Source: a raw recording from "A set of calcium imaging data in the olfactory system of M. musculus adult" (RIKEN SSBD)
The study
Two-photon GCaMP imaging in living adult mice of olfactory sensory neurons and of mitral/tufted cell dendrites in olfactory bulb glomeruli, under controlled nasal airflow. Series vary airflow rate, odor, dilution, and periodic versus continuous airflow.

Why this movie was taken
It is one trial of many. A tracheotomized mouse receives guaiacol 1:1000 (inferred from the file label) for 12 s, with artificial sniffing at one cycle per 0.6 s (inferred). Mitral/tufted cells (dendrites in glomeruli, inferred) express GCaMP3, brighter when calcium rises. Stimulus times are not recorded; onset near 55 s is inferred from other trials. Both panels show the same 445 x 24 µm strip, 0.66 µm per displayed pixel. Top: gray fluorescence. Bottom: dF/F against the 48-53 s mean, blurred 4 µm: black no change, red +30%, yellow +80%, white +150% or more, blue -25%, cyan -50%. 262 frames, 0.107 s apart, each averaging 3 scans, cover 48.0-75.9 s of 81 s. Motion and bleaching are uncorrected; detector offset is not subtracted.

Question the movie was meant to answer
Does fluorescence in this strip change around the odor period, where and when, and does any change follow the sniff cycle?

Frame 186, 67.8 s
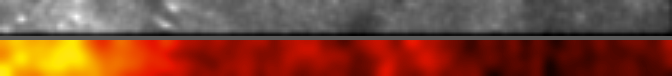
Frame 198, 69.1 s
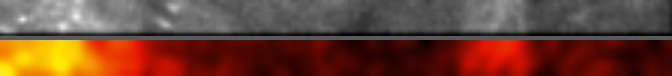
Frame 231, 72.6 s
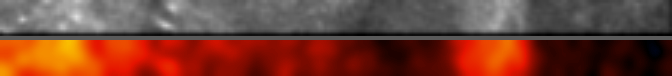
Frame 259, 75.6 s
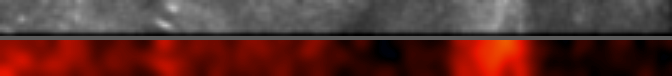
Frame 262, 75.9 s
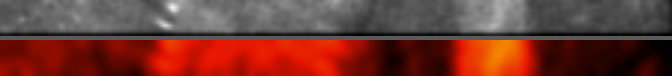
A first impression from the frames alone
Airflow-paced pulses stay about twice their pre-odor size for at least 8 s after the odor, only in the airflow-sensitive territories. Seen: before the odor these territories swing by about 15-18 percentage points per sniff; afterwards by about 26-37, around raised means. The hotspot, strongest during the odor, returns to near baseline with a few points of swing. Inference: the after-effect follows airflow sensitivity rather than odor response size, suggesting that recent odor raises the gain of mechanically driven or weak sensory input. Retained odor acting on more sensitive receptors, or a supralinear indicator working from raised calcium, could give the same map.

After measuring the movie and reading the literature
Sniff-paced signals stay doubled after odor ends
In one recording from a mouse's smell centre, two patches that already pulsed gently with each artificial sniff pulsed about twice as strongly for at least eight seconds after the odor seemed to end, while the patch that responded most to the odor went quiet; why is not known.

The decisive controls are missing: no no-odor valve trial, no measured odor clearance, no second trial. What follows is one trial, and its cause is untested.

Before guaiacol, several territories brighten weakly with each artificial sniff, every 0.60 s. Odor times are not recorded; the fall at about 67.2 s, 12 s after the rise, is taken as offset. During odor all territories brighten.

Afterwards they part company. The hotspot, strongest during odor, returns to pulses of 0.11 (0.10 before). The paired-process territory pulses at 0.54 against 0.27 before, the broad patch at 0.46 against 0.24, to the end of the movie. In each of these two, 11 of 11 post-odor sniffs exceed the largest pre-odor sniff; in the hotspot, 0 of 11. The reader's central observation stands for two territories of about four or five.

Its rule is weaker. Right of x=160 the increase ranks with pre-odor pulse size (rho 0.91 against 0.39 for odor response), but the left territory, which pulsed at least as much as the hotspot before odor, stays bright, largely loses sniff locking and shows no larger locked pulse. Its unlocked excursions do grow, in 7 of 11 sniffs. The doubling is also absolute: relative to the raised mean it is 1.2-1.35-fold and depends on unknown background.

Three causes were weighed. A supralinear indicator may contribute, especially if background is high. Yet the paired-process signal fell to 0.03 at 67.9 s and the next pulse rose 0.70, twice the largest pre-odor rise; this is a single event. Pure amplification of the airflow pulse predicts unchanged relative timing. Instead the lag between broad patch and paired-process territory moved from 1 to -24 degrees during odor and stayed there, in 18 of 18 sub-region pairs, with within-territory controls at 0-4 degrees; a kinetic indicator model gave the opposite sign. This favours persisting odor-like drive, such as retained odorant or outlasting activity. Against it, lags involving the hotspot and left territory are not odor-like afterwards, and the dip and rebuilding at offset do not look like simple washout. Changed airflow is unlikely given the unchanged hotspot. Frame averaging and offset cannot create the territory difference; excerpting hides recovery.

The record reports no results and the probable source paper could not be opened. The nearest paper opened, PMC6597857, describes post-odor sniff transients from incomplete clearance; PMC13066794 describes post-odor maps unlike odor maps. The selective 8-s doubling was not found in what I read.

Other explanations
1. Odor raises the gain of mechanically driven input (the reader's inference), about 20%. Needs a no-odor valve trial and proof of clearance; neither exists. Against: B-D lag shifts to its odor value in 18 of 18 sub-region pairs; A/A2 had pre-odor pulses but no larger locked pulse. For: B and D have the largest pre-odor pulses and C, with the largest odor response, shows none. A gain change that also shifts latency would survive.

2. Supralinear indicator working from raised calcium, about 12% as whole cause; likely a contributor. Needs calibration; not available. For: mean-normalised gain is only x1.2-1.35; a Hill model (assumed exponent 2.3) gives x1.21 (B) and x1.35 (D) with no background, x1.86 and x2.34 if 80% of baseline is background. Against: D's first large post-odor pulse rose 0.70 from a trough of 0.03, against a largest pre-odor rise of 0.34 (one event in one territory; B's matching pulse rose 0.42 from 0.15, above its pre-odor range in size but from a raised trough). A with raised mean should be amplified x1.3-2.2 but its locked pulse was not. A simple kinetic indicator model shifts timing by at most 6 deg, and makes the brighter region (D) earlier, opposite to the data (assumed constants).

3. Changed airflow after valve switching, about 6%. For: disturbed sniff at 67.3-67.9 s; all fitted phases move at offset. Against: C unchanged (x1.04), period 0.60 s.

4. Motion, focus, scaling or light spread, about 2%. Against: territory borders, background subtraction, sub-pixel shifts. Z-focus not measured.

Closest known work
Nearest opened: PMC6597857 (in part): artificial inhalation and two-photon imaging of mitral/tufted cells. Same: small inhalation-locked transients right after odor, attributed to incomplete clearance; mitral responses outlast sensory input. Differs: 0.25 Hz sniffing; in the passages read no comparison of post-odor with pre-odor air pulses, nor link to airflow sensitivity. Left as new: an 8-s doubling of air-paced pulses in two territories, absent in the strongest odor responder, with a shifted relative lag.

- PMC13066794 (in part): glomerular mitral/tufted activity persists for seconds after odor and is anticorrelated with the odor response. Same: post-odor map unlike the odor map. Differs: awake, passive odor presentation; sniff-resolved pulse size not treated in passages read. It cites earlier odor-afterimage work, not opened.
- PMC13116878 (in part): basal glomerular activity depends on airflow; cites Iwata 2017 for airflow responses varying by glomerulus. No seconds-scale post-odor change in sniff pulses in passages read.
- PMC7378796 (in part): sniff-locking of sensory and projection neurons; no post-odor gain in passages read.
- PMC4585128 (abstract only): 30-s odor habituates later odor responses through reduced peripheral input; opposite direction, tested with odor.
- Iwata 2017 and Connelly 2015 (not opened; cited): airflow phase coding; mechanosensitivity through odorant receptors.

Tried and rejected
- Absolute sniff phase before versus after: rejected, because a 0.005 Hz frequency error over 21 s shifts phase by about 38 deg and best-fit frequencies vary 1.6615-1.6735; relative lags used instead.
- Doubling as an effect of display black level or shared background: the absolute ratio survives, the mean-normalised ratio does not reliably exceed 1.
- Lateral motion as source of pulses: rejected.
- B-D lag as an effect of region choice: rejected, 18 of 18 sub-region pairs agree.
- B-D lag as indicator kinetics at raised calcium: not supported, wrong sign and at most 6 deg in the model.
- A's larger max-minus-min (7 of 11 sniffs) as enlarged sniff pulse: not accepted, since locking is poor (R2 0.17), but kept as evidence against clean specificity.
- Recovery time constant: not attempted, since the movie ends before recovery.

